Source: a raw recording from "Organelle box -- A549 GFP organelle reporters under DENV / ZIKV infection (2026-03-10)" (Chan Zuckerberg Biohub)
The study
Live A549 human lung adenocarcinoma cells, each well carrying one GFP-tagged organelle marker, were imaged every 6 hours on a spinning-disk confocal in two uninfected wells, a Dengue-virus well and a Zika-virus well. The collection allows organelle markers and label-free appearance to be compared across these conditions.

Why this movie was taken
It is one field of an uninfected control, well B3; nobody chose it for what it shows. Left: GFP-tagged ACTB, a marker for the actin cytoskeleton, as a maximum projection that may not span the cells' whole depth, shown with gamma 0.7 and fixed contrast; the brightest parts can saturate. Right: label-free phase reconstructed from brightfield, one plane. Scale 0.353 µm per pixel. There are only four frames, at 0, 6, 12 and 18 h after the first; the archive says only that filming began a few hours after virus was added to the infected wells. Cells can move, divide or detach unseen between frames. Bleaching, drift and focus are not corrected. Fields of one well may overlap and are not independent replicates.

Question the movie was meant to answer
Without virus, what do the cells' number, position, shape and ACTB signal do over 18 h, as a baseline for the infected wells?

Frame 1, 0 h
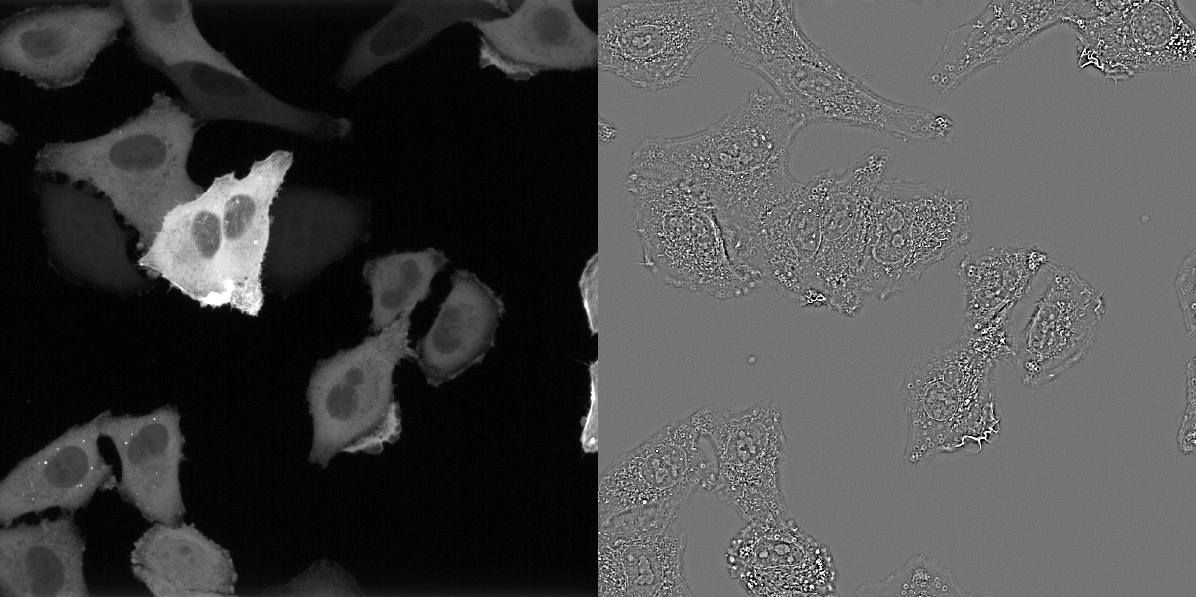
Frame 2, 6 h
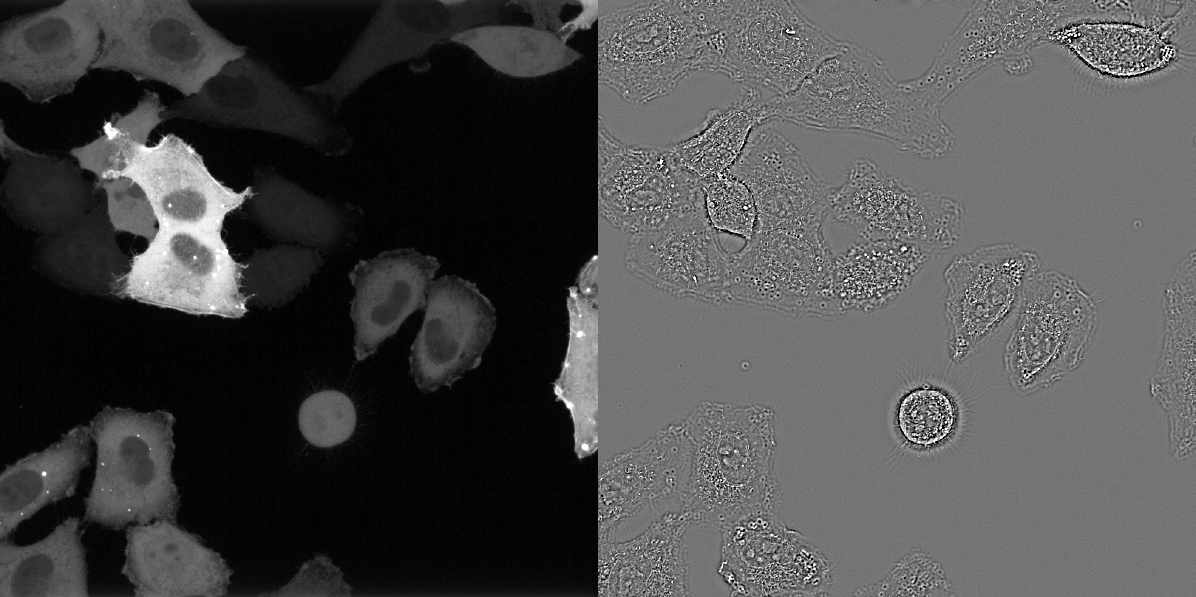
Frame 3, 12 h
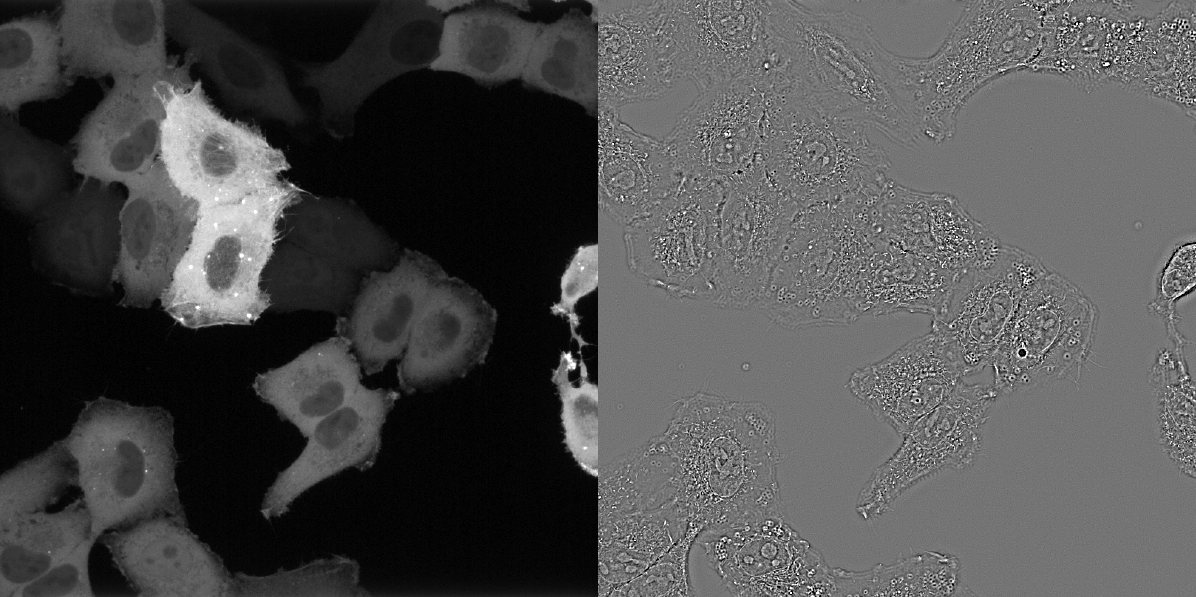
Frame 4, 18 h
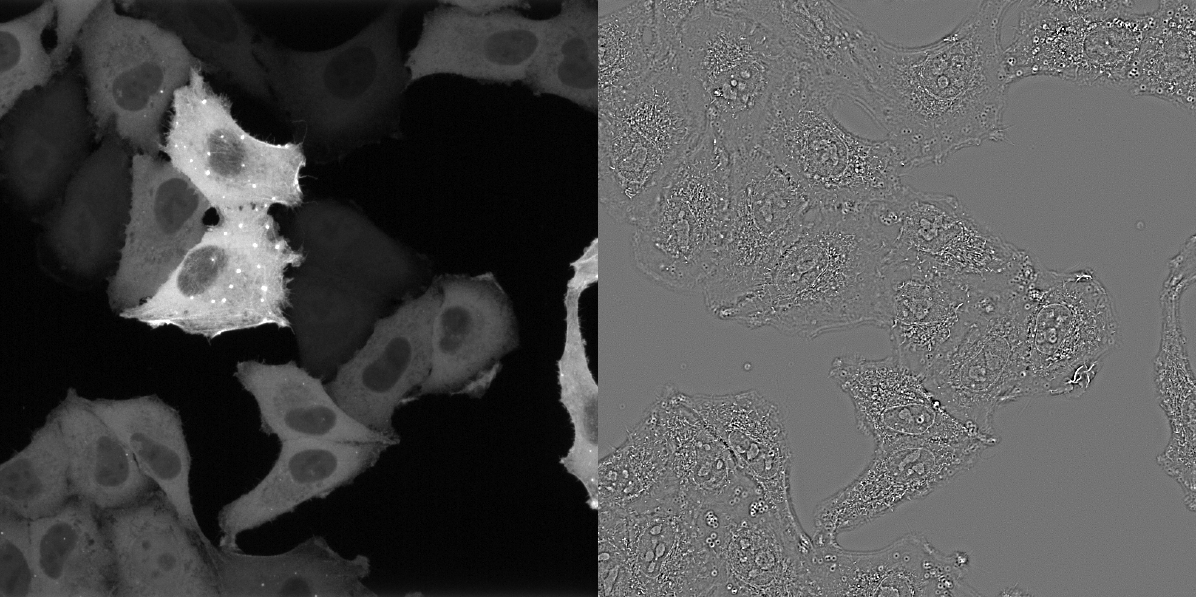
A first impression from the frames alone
Apparently binucleate bright cell becomes two cells with a slowly appearing boundary: late-resolved sisters or cytofission in interphase. Seen: at 0 h two close nuclei share one outline with no ACTB boundary. At 6 h the nuclei lie on either side of a waist, still without a visible boundary. At 12 h a thin seam appears, and at 18 h it is perforated and the halves are pulling apart. The notes settle on tightly joined sisters. The same sequence would also fit a binucleate cell (failed cytokinesis) torn into two mononucleate cells by opposed traction, which is known in some cultured cells as traction-mediated cytofission. Supporting that inference, the 6 h shape is a dumbbell with protrusive ends pointing opposite ways, and neither half has visibly rounded. A boundary hidden in the bright, partly saturated projection is the simpler alternative.

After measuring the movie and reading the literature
Late-appearing border between two bright sister cells
One bright cell that seems to have two nuclei becomes two cells with a visible border over 18 hours; its own division was not filmed, but a cell that did divide nearby shows the same hidden-then-visible border, so recently born sister cells are the likeliest explanation.

What cannot be tested comes first. No membrane, DNA or midbody signal is shown, the raw z-stack is not available, and the mitosis that made this pair was not filmed. The sequence is seen; its cause is inferred.

The sequence is real in 1 two-nucleus body. The brightest body has two nuclei under one outline at 0 h, a waist between them at 6 h, a ragged seam at 12 h and a narrow perforated contact at 18 h. A dip test added after the first submission finds the visible seams at 12 h (0.18, null fraction 0.02) and 18 h (0.30, 0.00), and none at the places tested at 0 h (-0.01) or 6 h (0.01). The border therefore appears late in GFP. That does not show that it formed late.

Could the data have made this look? Yes. A maximum projection adds no depth, so a sloping or overlapped border between two equally bright cells can vanish. Six-hour gaps hide any division before filming and the moment of parting. Saturation is too sparse to do it alone (0.1-1.6 % of inter-nuclear pixels).

The field holds one direct control. A round mitotic cell at 6 h is followed at its place by a two-nucleus body whose border gives no dip at 12 h (0.02) and a strong one at 18 h on one side (0.39). Nuclei of the bright body at 0 h are similar in size to that pair's at 12 h. In 1 of 5 other movies a bright pair repeats the whole sequence, and in 1 other a pair's border becomes more and less visible.

Several results go the other way. The control's other side has no dip even at 18 h. The earlier path detector did flag the control at 12 h, while missing the bright pair's visible seam. A second probable division in the field shows a faint line at 12 h. The 0 h phase line may be nuclear envelope. Small nuclei also fit a fresh failure of cytokinesis.

Traction-driven parting after halted cytokinesis is published (nearest opened: PMC5823655; also PMC6702736), and so is mistaking neighbours for a binucleate cell (PMC11755469). No paper accompanies the data.

I put ordinary, recently born sisters at about 85 %, cytofission and late bridge rupture at about 7 % each. The claim is limited to this pair. The practical caution is that this projection alone does not establish that a cell is binucleate.

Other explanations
1. Traction-mediated cytofission of a truly binucleate cell, about 7 %. For: opposed ends and a waist at 6 h, no rounding seen, no GFP dip at 0 or 6 h. Against: 1 filmed division gives a similar look; reported as rare (about 2 % of cells per cycle after induced block, as cited in PMC5823655). Test needed: membrane label or bleaching; cannot be run.
2. Incomplete abscission, sisters joined by a residual bridge and parted late, about 7 %. The 18 h multi-point contact looks like a broad interface, but a thin bridge would not be resolved.
3. Display saturation alone: rejected as main cause (0.1-1.6 % of inter-nuclear pixels).
4. Unseen mitosis after 0 h, about 1 %: two nuclei in every frame, with no smaller pair appearing.

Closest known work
Nearest opened: PMC5823655 (passages). Human fibroblasts halted late in cytokinesis, with two close nuclei, are parted by migration traction after re-plating; cells made binucleate by cytochalasin D were not parted this way. Same: close nuclei, then separation. Differs: induced block, known cytokinesis state. It cites Choudhary et al. 2013 PNAS (searched for; not found or opened) for fission of binucleate epithelial cells.
PMC6702736 (opened at passages): septin-held bridges broken by traction after 5-6 h of adhesion. Same theme, induced condition.
PMC11755469 (opened at passages): adjacent adherent mononucleate cells mistaken for binucleate. Same pitfall; fixed cells, nuclei-only stain.
PMC2645504 (abstract only) and PMC4571092 (opening only): not opened.
Left as new: only that GFP-ACTB projection of these A549 cells has this pitfall; no new biology.

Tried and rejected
Minimum-path seam detector: missed the visible 12 h seam, replaced by the dip test; the two disagree on the control pair at 12 h. First nuclear segmentation: merged objects, replaced. Polar phase profile: could not tell cell border from nuclear envelope. Summed GFP of the pair: threshold-dependent, not used. Two dividing bodies in uninfected2_15 at 0 h: daughters could not be matched securely in the crowd, so not counted. Four touching cells in uninfected1_4: no filmed mitosis, not counted. Saturation alone: rejected.

